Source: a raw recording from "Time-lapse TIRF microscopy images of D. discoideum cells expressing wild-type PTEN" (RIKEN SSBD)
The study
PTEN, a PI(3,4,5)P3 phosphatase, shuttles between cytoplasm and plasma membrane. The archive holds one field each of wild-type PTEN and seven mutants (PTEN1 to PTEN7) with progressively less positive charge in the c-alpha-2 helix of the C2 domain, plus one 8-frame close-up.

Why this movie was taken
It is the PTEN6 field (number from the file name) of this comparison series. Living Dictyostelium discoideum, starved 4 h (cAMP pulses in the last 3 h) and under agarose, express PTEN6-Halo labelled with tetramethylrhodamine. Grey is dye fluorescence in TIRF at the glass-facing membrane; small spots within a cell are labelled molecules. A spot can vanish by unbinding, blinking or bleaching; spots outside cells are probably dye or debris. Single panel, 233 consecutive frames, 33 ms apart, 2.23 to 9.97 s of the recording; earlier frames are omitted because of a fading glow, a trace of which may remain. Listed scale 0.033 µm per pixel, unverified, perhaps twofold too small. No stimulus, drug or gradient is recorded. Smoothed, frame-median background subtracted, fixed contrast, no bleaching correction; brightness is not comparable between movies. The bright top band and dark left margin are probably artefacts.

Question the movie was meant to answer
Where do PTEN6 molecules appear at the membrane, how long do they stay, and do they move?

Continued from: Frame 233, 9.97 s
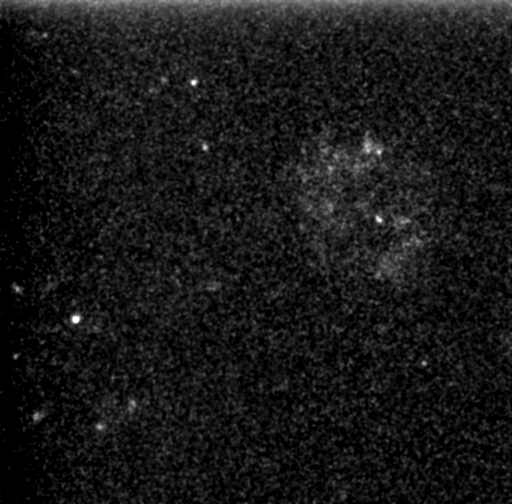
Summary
PTEN converts PI(3,4,5)P3 to PI(4,5)P2. In other work it cycles between cytosol and membrane and is excluded from PI(3,4,5)P3-rich fronts [PMC6203803], so where and how long it docks helps set polarity. Docking uses an N-terminal PI(4,5)P2-binding motif and basic C2 residues [PMC7048775], and PTEN6 has lost some of that charge.

Here PTEN6 appears over one probable cell whose rounded basal contact hardly moves from 2.23 to 9.97 s. Candidate molecules appear and vanish throughout, nearly all within 0.2 s. The soft signal beneath them is stable: in every second the upper region is brightest, near twice the footprint average, followed by the lower region. It strengthens at 5.27–5.43 and 5.93–6.53 s, while spots between the two regions cluster only around 4.17–4.60 s. Continual docking, release and local diffusion within a fixed pattern of contact or docking lipid fit best. No front or rear emerges. Fainter fixed patches on the left are probably contacts of other cells.

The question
Partly. Where: across the footprint, with a lasting preference for the upper region. How long: about 98% of tracked spots last 0.2 s or less and most show in one frame, some of which will be noise. Sharp spots that last longer barely move (8.24–8.84 s, about 0.6 s; 6.67–6.97 s), as do dimmer, flickering ones (4.23–4.80 s), so stuck dye or unusual anchoring could explain them. One point lit at 2.40–2.53 s lights again at 2.77–2.87 s, so blinking can split a dwell. Intense spots are about as dense on the left outside this footprint as within it, so no single bright spot is securely PTEN6. Movement: only suggested (4.17–4.23 s); the shift at 3.53–3.60 s is probably a separate arrival.

TMR on PTEN in fixed cells bleached at about 0.1 per second in other work [PMC3542079], and spots in the wild-type field of this series can last seconds, so bleaching alone is unlikely to end most visits. Under the same detection rule, about 15% of wild-type tracks last 0.5 s or more, against 1 of 551 here, and sharp spots are far denser. This agrees with the lost charge making visits rarer and shorter, but it compares one cell each, with labelling and expression unknown.

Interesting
1. Single spots turn over in a fraction of a second, yet the upper region stays brightest for nearly 8 s. A lasting closer contact, showing more cytosolic and fast-moving PTEN6, or a stable area of docking lipid could do this. The pattern is well supported, its cause uncertain. Imaging a cytosolic Halo protein and a membrane dye in the same cell would separate contact from docking.

2. PTEN6 signal is mostly soft haze, while wild-type PTEN forms many crisp spots that hold still. Losing charge may remove the stable docked state and leave touches too brief or mobile to focus. Moderate confidence from one cell each. Comparing dwell times in many cells at matched labelling, with several frame rates, would test it.

3. Within the upper region, visits seem to gather for up to about 0.6 s (5.93–6.53 s). Short-lived PI(4,5)P2 patches could recruit molecules in turn; chance or membrane approach is also plausible. Low to moderate confidence. Co-imaging a PI(4,5)P2 sensor and comparing arrivals with random simulations would test it. Brief rings around a dim centre (2.53 and 9.54 s) each last about one frame and are probably chance.

